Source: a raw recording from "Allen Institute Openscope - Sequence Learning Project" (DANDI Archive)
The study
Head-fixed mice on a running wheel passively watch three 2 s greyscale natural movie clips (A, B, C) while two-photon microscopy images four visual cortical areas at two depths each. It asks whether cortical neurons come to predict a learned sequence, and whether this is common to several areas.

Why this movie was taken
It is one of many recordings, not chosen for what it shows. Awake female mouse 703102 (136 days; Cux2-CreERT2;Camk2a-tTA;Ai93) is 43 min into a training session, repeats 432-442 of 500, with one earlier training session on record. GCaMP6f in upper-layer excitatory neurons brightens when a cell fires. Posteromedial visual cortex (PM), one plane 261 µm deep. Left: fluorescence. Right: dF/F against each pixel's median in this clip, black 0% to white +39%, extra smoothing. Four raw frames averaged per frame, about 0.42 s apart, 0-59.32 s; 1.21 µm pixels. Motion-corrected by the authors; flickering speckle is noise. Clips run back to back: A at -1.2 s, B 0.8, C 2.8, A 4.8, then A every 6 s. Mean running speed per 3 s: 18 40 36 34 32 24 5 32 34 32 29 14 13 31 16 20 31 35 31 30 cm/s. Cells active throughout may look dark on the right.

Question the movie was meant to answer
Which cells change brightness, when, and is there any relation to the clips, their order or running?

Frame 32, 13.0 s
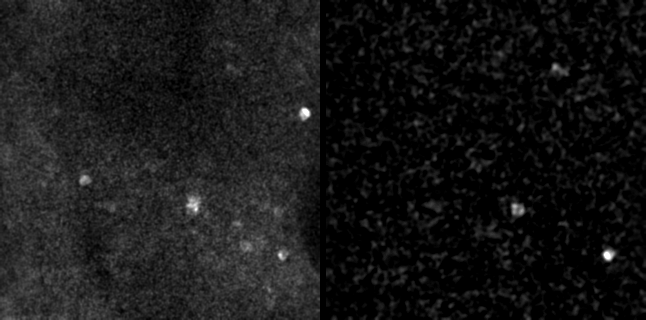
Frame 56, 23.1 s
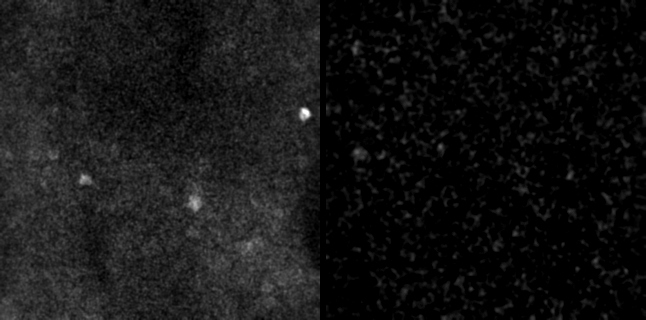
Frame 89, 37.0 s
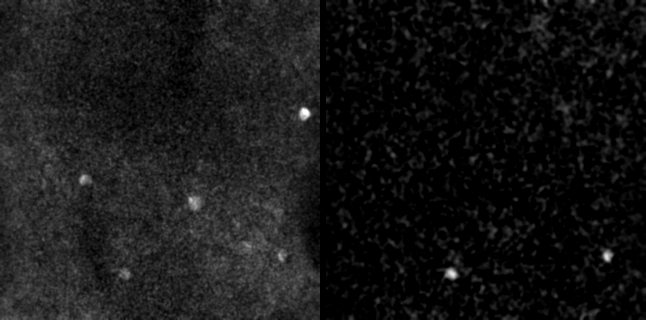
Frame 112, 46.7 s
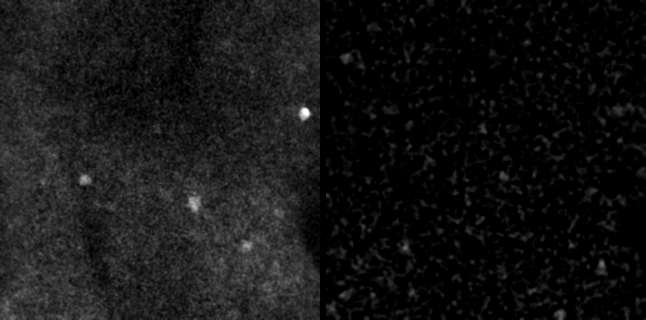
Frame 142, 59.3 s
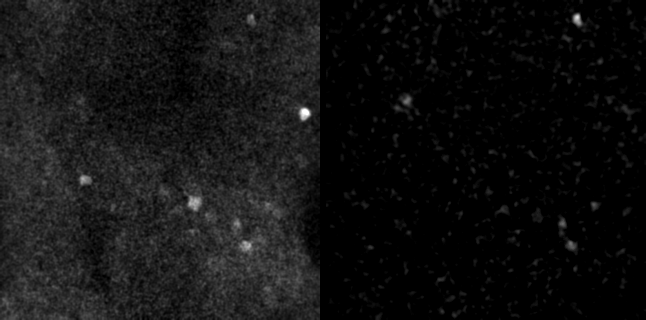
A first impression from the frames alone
One PM neuron marks the end of clip A in eight successive cycles after missing the first two. Frames: the neuron is silent at the A-B switches at 0.8 and 6.8 s. It is then raised at every switch from 12.8 to 54.8 s, weakly at 18.8 s, and a few rises begin just before B. Most nearby cells fire irregularly, so this timing stands out. Context from the summary: in a later random-order recording, the cell at this position responded at all seven A endings, whatever followed. Inference: late-A content is the simplest drive, since a prediction of B should depend on B being next. A learned expectation that something will change is still possible.

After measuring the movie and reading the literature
One visual neuron fires as one clip ends
One neuron in one mouse's higher visual cortex brightened at 23 of 27 endings of a particular two-second film clip over three recordings in a week, whatever came next in the random-order one, so it most likely responds to that clip's last moments or its disappearance rather than predicting the next clip.

Two limits first. The test that would separate A's last frames from A's disappearance, showing A truncated or held, cannot be run here, and frames wholly before the switch show no consistent rise. So I do not claim that the cell fires before A ends. Nor was any recording from before the first training session available.

What is seen is one neuron near the right-hand vessel in posteromedial visual cortex. After background subtraction it reaches z 2.5 at 8 of 10 A endings here and at none of 19 others. No phase jitter in 20,000 matched it, and it was the most reliable of 102 spots. The weak first two cycles are not clearly separate from another weak, counted one, and running does not explain them.

The same mouse on other days decides most of the interpretation. Counting three movies, 23 of 27 A endings and 1 of 60 other endings reach threshold. In random order 7 of 7 A endings respond, including the three followed by grey, A or C. Identity across days rests mainly on registered position, within about two pixels; shape agrees but decoys nearly match it. B onset is therefore not the sole cause, and neither a prediction of B nor a general expectation of change is needed. Against a pure A-end account, half of the day-134 responses peak about a second into B, and B after other stimuli adds a little. I infer drive by the end of A plus a smaller contribution from early B.

Averaging four raw frames blurs timing by 0.42 s and makes the order of response and switch uncertain, but cannot create locking to A and not to B or C. The measurement uses the fluorescence panel, not dF/F, so its median baseline is not involved; one frame in each of two movies contains saturated pixels in the soma, which can only lower a peak. The minute was an excerpt, but two further excerpts repeat the result.

A longer response when B follows A appeared in 4 of 4 against 3 of 3. It was found after the fact, a neighbouring cell does not show it cleanly, and I give it 10%.

The nearest opened paper reports movie fields in nearly all AM-PM units (PMC10619982); V1 episodes keep time while gain varies (PMC8397750). What is left as new is one PM cell, in one mouse, followed over a week. It also warns that in a fixed sequence a cell firing near the next item can look predictive until the order is broken.

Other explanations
(1) A's final frames versus A's offset: not separated. The model onsets before the switch are not trusted, since they hit the pulse-length bound and frames wholly before the switch show no consistent rise. About even. Needed: truncate A or hold its last frame; cannot be run here. (2) B onset as sole cause: excluded by 3 of 3 A endings not followed by B, and by 5 B onsets after non-A without a switch response. B as an added drive: likely, see against. (3) Prediction of B specifically: about 5%; the response does not depend on B following, but an A-cued prediction issued regardless cannot be excluded, and no pre-training recording was available. (4) Generic expectation of change: disfavoured, 1 of 60 other endings. (5) Running: excluded (r -0.04; stationary in rec_16015744). Pupil or eye movement: untested. (6) Artefact: motion, light and ring leakage unlikely (ring r 0.27, 0.37, 0.15; global r 0.19, 0.46, 0.16). The 0.37 and 0.46 on day 134 are the weakest point. (7) Wrong cell across days: unlikely.

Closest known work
Nearest: PMC10619982 (passages opened): Neuropixels; 97% of AM-PM neurons tuned to movie sub-segments, some fields 66 ms or shorter, visual selectivity much less affected by scrambling than hippocampal. Same: PM, passive movie, brief field. Differs: spikes, one movie, no cross-day tracking or A-B-C training. Left as new: one PM cell followed over a week through fixed and random order. PMC8397750 (opened): V1 movie episodes stable in time, unstable in gain over weeks. Same: stable timing, variable gain. Differs: V1. PMC8397766 (opened): V1 movie responses drift across sessions; whether higher areas stabilise is left open. PMC10849505 (opened): V1 gratings; training shifts cells to fire at onset or just before the next element. Same: activity near a learned transition. Differs: here A endings without the learned successor also respond. PMC13496207 (abstract opening only): ramping in naive animals, not prediction.

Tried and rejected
Running as cause of the weak first two cycles. Ring or global light. B onset alone, and any switch. Model-fitted onset as proof of firing before the switch: withdrawn after the whole-frame check. Soma shape as strong identity evidence: decoys score nearly as high. 'Recruitment' after two missed cycles: the cell already responded two days earlier, so gain variation is simpler. A-end cells in two other mice: none at AUC>0.95, though one of those movies has C-end and B-end cells, so the measure can find them.

